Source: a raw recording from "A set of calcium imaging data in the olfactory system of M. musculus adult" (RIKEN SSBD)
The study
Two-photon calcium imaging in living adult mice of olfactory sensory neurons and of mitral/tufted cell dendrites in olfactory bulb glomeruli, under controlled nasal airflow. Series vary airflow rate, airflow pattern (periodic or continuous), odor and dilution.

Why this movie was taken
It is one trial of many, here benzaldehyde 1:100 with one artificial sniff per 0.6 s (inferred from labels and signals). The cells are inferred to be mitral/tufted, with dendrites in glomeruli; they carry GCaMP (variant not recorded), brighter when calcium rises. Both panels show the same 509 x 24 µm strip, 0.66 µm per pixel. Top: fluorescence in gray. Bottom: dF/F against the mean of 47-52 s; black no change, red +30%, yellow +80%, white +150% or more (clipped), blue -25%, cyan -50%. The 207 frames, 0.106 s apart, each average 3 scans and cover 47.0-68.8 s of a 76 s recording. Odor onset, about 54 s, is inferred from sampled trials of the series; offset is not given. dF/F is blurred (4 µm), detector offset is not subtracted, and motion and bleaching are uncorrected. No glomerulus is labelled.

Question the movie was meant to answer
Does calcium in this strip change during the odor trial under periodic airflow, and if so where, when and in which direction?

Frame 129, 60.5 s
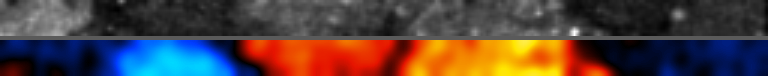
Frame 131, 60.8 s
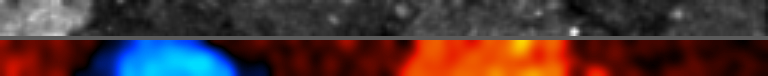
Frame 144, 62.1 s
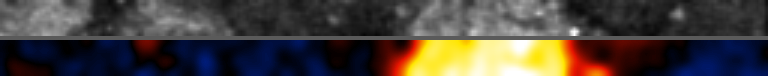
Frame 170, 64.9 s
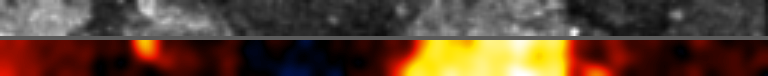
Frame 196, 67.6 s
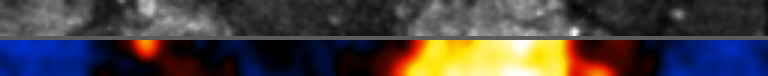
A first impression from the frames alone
One driven glomerulus switches to a high, nearly unmodulated calcium plateau after the odor rhythm stops. The frames show the mitral/tufted dendrites of this territory dipping to about +45% at 60.8 s, climbing past +100% by 61.1 s and holding about +90-115% to 68.8 s. The ends keep following the sniff throughout. The nearer territory, driven just as strongly during odor, is back near baseline. A re-climb within about 0.3 s cannot be slow calcium clearance. The stop, dip and re-ignition look more like a second active state than a decaying tail. Post-odor persistent activity is known in mitral/tufted cells and in some receptor inputs. The glomerulus-specific re-ignition with near loss of sniff rhythm is what stands out. Prolonged receptor-neuron firing, recurrent excitation among sister mitral and external tufted cells, and dendritic plateau potentials are inferences.

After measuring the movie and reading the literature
One glomerulus relights after odor, sniff rhythm inverted
In one trial in one mouse, when the odor rhythm ended, one of two strongly driven odor-processing units in the olfactory bulb went dark, while the other dipped for about half a second, jumped back to about 80% of its mean odor-period signal for at least 8 seconds, and kept only a faint sniff rhythm that ran about half a cycle out of step with the one it had during odor.

What is missing comes first: one trial in one animal, with no odor record, no receptor-terminal imaging, no repeat trials and no frames after 68.8 s. The event is seen; its cause is untested.

Two neighbouring glomerular territories fire strongly with each artificial sniff of benzaldehyde. When the odor rhythm ends near 60.3 s they part. The nearer falls to baseline with a time constant of 0.19 s. The farther falls with it to +44% at 60.8 s, turns, reaches +104% by 61.1 s and is still at +97% at the end of the file.

The turn is not slow calcium clearance. With the neighbour's decay as the clearance, the inferred drive sits low for about 0.4 s, then roughly triples within one or two frames. All 30 sub-blocks of the territory turn at frame 130 or 131; none of 24 does in the neighbour. A focus shift is unlikely: a bright punctum beside it keeps its contrast.

The first reader said the rhythm was nearly lost. It is about an eighth as deep as in odor, but what remains is real and inverted: in phase with the right end of the strip in 8 of 8 odor cycles, in antiphase in 11 of 11 afterwards, while both ends hold their phase. The territory suppressed during odor inverts too, also 11 of 11. I first read this as sniffs subtracting from a tonic drive. The suppressed territory speaks against that: its late pulses rise from a floor, which looks like delayed excitation. In the plateau territory the two cannot be separated.

I favour, at about even odds, sensory drive that outlasts the odor, from residual odor on a sensitive receptor or prolonged receptor-neuron firing. A benzaldehyde-preferring glomerulus of very high sensitivity is known, and this territory's troughs rise during odor while its neighbour's do not (eight troughs). Against it, a plain odor tail should not dip and climb. The main rival is a self-sustained state among sister dendrites. Bistability and odor-triggered long bursts support it, but the trough means it would have to be re-triggered, and the glomerular depolarisations I found last about 1.5 s.

Activity outlasting odor is known; PMC4254087 is the nearest paper I could open. The dip, the territory-wide step and the inversion together were not found in what could be opened. The source paper could not be read and may plot this trial. Imaging this glomerulus's receptor terminals with an odor record would separate sensory from self-sustained drive.

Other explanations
1. Self-sustained postsynaptic up-state (sister mitral/external tufted recurrence, NMDA or plateau potentials), about 30%. For: synchronous step, near-loss of rhythm, over 8 s; mitral bistability and odor-triggered long bursts are reported (PMC4254087). Against: D crosses a deep trough first, so a latch would need a fresh trigger; glomerular long-lasting depolarisations found averaged about 1.5 s (PMC12044044).
2. OFF/rebound excitation, or receptor neurons leaving depolarisation block, about 10%. For: timing, and B's delayed rise. Against: D was strongly excited, not suppressed, in odor. Not separable from the main explanation here.
3. Odor-delivery fault, odor continuing or re-entering at lower concentration, about 8%. C shut off within 0.7 s and A recovered on the next sniff, so most odor had gone; a leak seen only by D is not excluded.
4. Focus shift, motion, repeated frames, saturation or display, about 2%: punctum contrast and registration stable, C and D move in opposite directions, gray data agree.
5. Slow indicator clearance: excluded by the rise.
For the phase inversion alone: sniff-locked lateral inhibition (described in PMC3432043) versus late excitation. D does not decide; B favours late excitation.

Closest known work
Nearest opened: PMC4254087 (opened, passages), rat mitral cells; odors often trigger prolonged bursts, attributed to regenerative plateau/bistability and likened to the odor 'afterimages' of Patterson et al. 2013. Same: activity outlasting odor. Differs: single-unit spikes, asynchronous even between adjacent cells, bursts mostly respiration-entrained. Left as new: the dip, the step across a whole glomerular territory, and the phase inversion, in 1 trial.
Patterson et al. 2013 PNAS (PMC3761593, tried, not in the collection): known only by title and that citation.
PMC3432043 (opened, passages): sniff-suppressed discharge, with lateral inhibition from neighbouring glomeruli as the authors' interpretation; odor can bring it on. Intracellular, rat; not linked to a post-odor plateau in the passages read.
PMC12044044 (opened, passages): tufted-to-mitral long-lasting depolarisation, about 1.5 s, patch recording under optogenetic stimulation; much shorter.
PMC3578271 (opened, passages): transient OFF responses in juxtaglomerular neurons, not M/T tufts.
PMC4994068 (opened, passages): sustained post-pulse firing of fly receptor neurons at high concentration.
PMC9352350 (opened, passages): high-affinity benzaldehyde glomerulus; no post-odor plateau in the passages read.
PMC3610170 (opened, passages): M/T calcium and sniff-linked offset responses in awake mice; here the sniff is imposed.
Matsumoto et al. 2009 J Neurophysiol on odor-induced persistent mitral discharge is recalled only, not found; a lead, probably closer than any opened paper.

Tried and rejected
Motion/focus (registration and punctum contrast): nothing that could produce D's change. Repeated frames: none. Saturation or colour clipping as cause of a flat plateau: the plateau lies below the odor peaks and the gray channel follows 33-unit swings. Slow clearance: rejected. A sub-patch carrying the step: rejected, 30 of 30 blocks rise, 0 of 24 in C. 'No rhythm left': rejected, a small inverted one remains. My own 'sniffs subtract from tonic drive' reading: withdrawn as a general statement, because B's pulses rise from a floor. C's post-odor phase: undetermined. The first registration attempt failed on a software argument and was redone.
Averaging or excerpting: each frame averages 3 scans, giving about 5.7 samples per sniff; A and F on the same frames keep phase, so sampling cannot invert D alone. Averaging can blur the step by about one frame but cannot make a re-climb. The excerpt ends at 68.8 s, so how the plateau ends is unseen.

